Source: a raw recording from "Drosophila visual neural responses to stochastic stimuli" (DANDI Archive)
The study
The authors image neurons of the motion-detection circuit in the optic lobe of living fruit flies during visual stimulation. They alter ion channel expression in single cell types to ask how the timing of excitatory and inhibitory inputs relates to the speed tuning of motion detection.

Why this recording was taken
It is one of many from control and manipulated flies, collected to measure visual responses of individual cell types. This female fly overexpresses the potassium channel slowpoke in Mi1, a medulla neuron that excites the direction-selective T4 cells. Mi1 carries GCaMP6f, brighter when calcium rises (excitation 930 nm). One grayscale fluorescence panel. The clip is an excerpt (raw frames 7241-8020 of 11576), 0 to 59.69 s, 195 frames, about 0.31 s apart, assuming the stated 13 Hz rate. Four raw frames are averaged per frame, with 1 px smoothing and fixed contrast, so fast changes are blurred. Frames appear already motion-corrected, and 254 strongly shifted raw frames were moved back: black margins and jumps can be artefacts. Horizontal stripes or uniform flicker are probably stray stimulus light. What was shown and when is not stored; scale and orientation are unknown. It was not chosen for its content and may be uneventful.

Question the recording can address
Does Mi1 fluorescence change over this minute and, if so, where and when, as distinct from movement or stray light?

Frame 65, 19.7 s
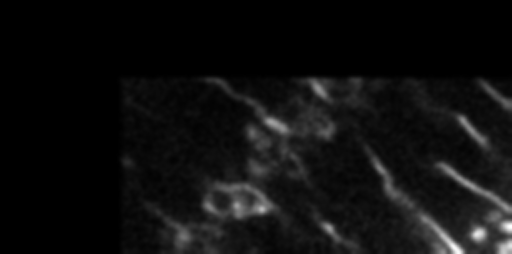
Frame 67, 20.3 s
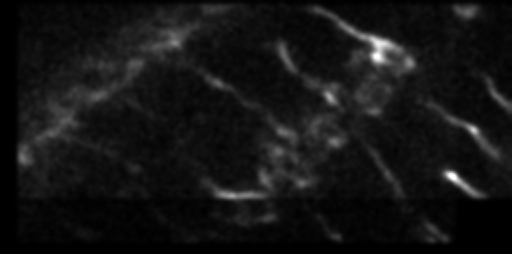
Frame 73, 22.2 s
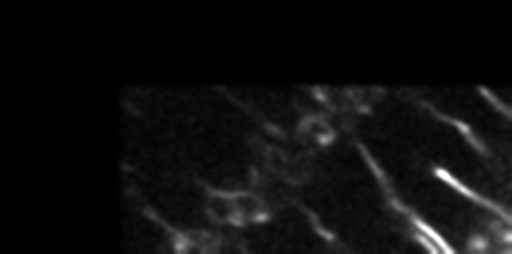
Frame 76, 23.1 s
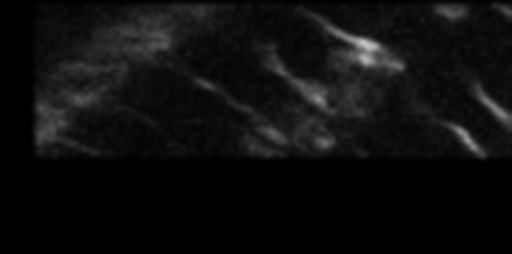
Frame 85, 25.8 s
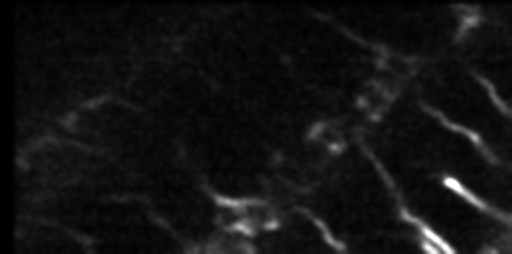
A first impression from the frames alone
Response patterns in epochs 30 s apart resemble each other, as if a three-epoch stimulus sequence repeats. Seen: at about 15-17 s and 45-48 s the lowest arbor is at its strongest and the arbor beside it joins as a loop. In the 4-9 s and 34-39 s epochs the lowest arbor is brightest late (8.3 and 39.1 s). In the 24-29 s and 54-59 s epochs the neighbour stays faint and the lowest arbor responds moderately. Inference: the columns may be following a repeated order of stimuli, which would make the local changes stimulus-specific rather than movement. Only two cycles are visible. The match is imperfect: the neighbour is also fairly bright at 4.6-4.9 s, and the middle arbor differs between 16.9 and 47.7 s.

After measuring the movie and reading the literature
Nerve arbors brighten alike 30 seconds apart
In one minute of one fly's brain recording, two neighbouring patches of Mi1 nerve endings brightened in a similar way about 30 seconds apart, which could mean a repeating visual stimulus, but only two cycles were seen, the likeness rests mainly on one pair of epochs, and none of four other flies tested showed it.

Mi1 neurons relay brightening from each point of the visual field to the T4 motion detectors. The first reader thought that two neighbouring arbors in one slowpoke fly repeated their response after three stimulus epochs, 30 s.

The main limits come first. The clip holds two cycles in one fly, the stimulus order is not stored, depth was not measured, and none of four testable other flies shows a 30 s preference, including a slowpoke fly excerpted at the same raw frames.

The resemblance itself is there. Stray light marks six epochs of about 5 s, one every 10 s. The lowest arbor and its neighbour are both strongest in epochs 2 and 5. In striped epochs they correlate 0.78 and 0.92 with themselves 30 s later and not at 10, 20 or 40 s. The best-matching partner is the epoch 30 s away in 5 of 6 epochs for each arbor. The strength rests unevenly on one pair: without epochs 2 and 5 the values are 0.44 and 0.77, and with x and y also removed 0.03 and 0.41.

Sideways movement alone does not explain it. The lowest arbor keeps its shape as its gain changes, the bright axon tip does not follow, and removing x, y and six other regions leaves 0.58 and 0.74. But the likeness is not private to these arbors: 38% of bright blocks share it, as do the outer layer (0.64) and the upper arbor (0.47). Spread of this kind fits a stimulus acting on many columns, or a depth change. The fraction of frame lost to motion correction correlates 0.51 at 30 s, and removing six image components lowers the arbors to 0.23 and 0.42, though these components contain neural signal.

Chance is also open. Shuffling epochs gives p of 0.03-0.05, for a lag chosen after viewing, and another fly shows an equally marked 40 s preference.

Processing could contribute. Averaging four frames blurs fast responses and smooths traces; moved-back frames cut off part of the lowest arbor early in epoch 4; a single optical plane cannot separate depth from calcium; and the one-minute excerpt limits the test to two cycles. Averaging or smoothing alone would not favour 30 s.

Local Mi1 responses to noise bars are known (PMC13211874), and repeated gray-separated sequences are normal practice (PMC8371135). The source paper could not be opened. What is left as new is a possible stimulus order in one recording. I put a repeating stimulus at 35-40%, chance at about 35% and recurrent depth change at about 22%. All 11576 raw frames would decide it.

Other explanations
1. Chance likeness of one strong pair plus trial variability (about 35%). For: p only 0.03-0.07 with lag chosen afterwards; A depends on pair 2-5; a 40-s-only preference in rec_15982811; 0 of 4 repeats. Against: B keeps 0.77 without that pair; best lags close to 30 s.
2. Depth or brain-position change recurring about every 30 s (about 22%, alone or mixed in). For: large shifts at 19-24, 31-35 and 50-54 s; lost-frame fraction correlates 0.51 at 30 s, 0.30 in on epochs and 0.48 in off epochs; layer 0.64 and upper arbor 0.47 share it; six image components cut the arbors to 0.23 (A) and 0.42 (B), though these also contain neural signal. Against: dropping large-shift frames leaves 0.75 (A) and 0.87 (B); median in-plane position differs by only a few px between epochs. Depth was not measured, and movement could itself be evoked by a repeating stimulus.
3. Stray light (under 2%): dark background 8.00 against 7.68 grey levels on/off.
4. Spliced or copied frames (under 1%): epoch crops differ in shift and fine structure.

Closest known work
PMC13211874 (opened, passages), the nearest: GCaMP6f two-photon imaging of Mi1 with flashes and ternary noise bars, giving local receptive fields. Same: cell type, indicator, visually driven local responses. Differs: C2 silencing, not slowpoke; the passages read do not mention a 30 s repeat. Left as new: only a possible three-epoch order in this one recording.
PMC8371135 (opened, passages): Tm9/T5; gratings 4 s with 4 s gray in pseudo-random order, sequence shown for five trials. Same: repeated gray-separated epochs. Differs: cells and protocol.
PMC9651947 (opened, passages): optic glomeruli with large shared trial-to-trial gain; bears on the chance rival. Differs: other neurons.
PMC5737883 (opened, passages): T4/T5 imaging with a 180 Hz projector; no Mi1 imaging in the passages read.
PMC9474608 (source): could not be opened.

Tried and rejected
Stray light as a stimulus fingerprint: no consistent lag, weak readout. Whole-field brightness: 30 s correlation 0.18. Raw autocorrelation elsewhere: rec_15982811 and rec_15983068 repeat at every 10 s, the on/off cycle, so the cycle mean was removed. Cycle-removed blocks do find the main-movie case, so the null elsewhere counts, within six epochs or fewer. The ring at top right has 0.69 over the clip but epoch shapes do not match (-0.19, 0.35, 0.00). My earlier statement that the upper arbor does not follow is withdrawn: it partly does. Off epochs: A has a higher value at 40 s (0.82) than at 30 s (0.37), B only 0.13 at 30 s, so the likeness of these arbors belongs to the striped epochs. Searches found no report of such a repeat.

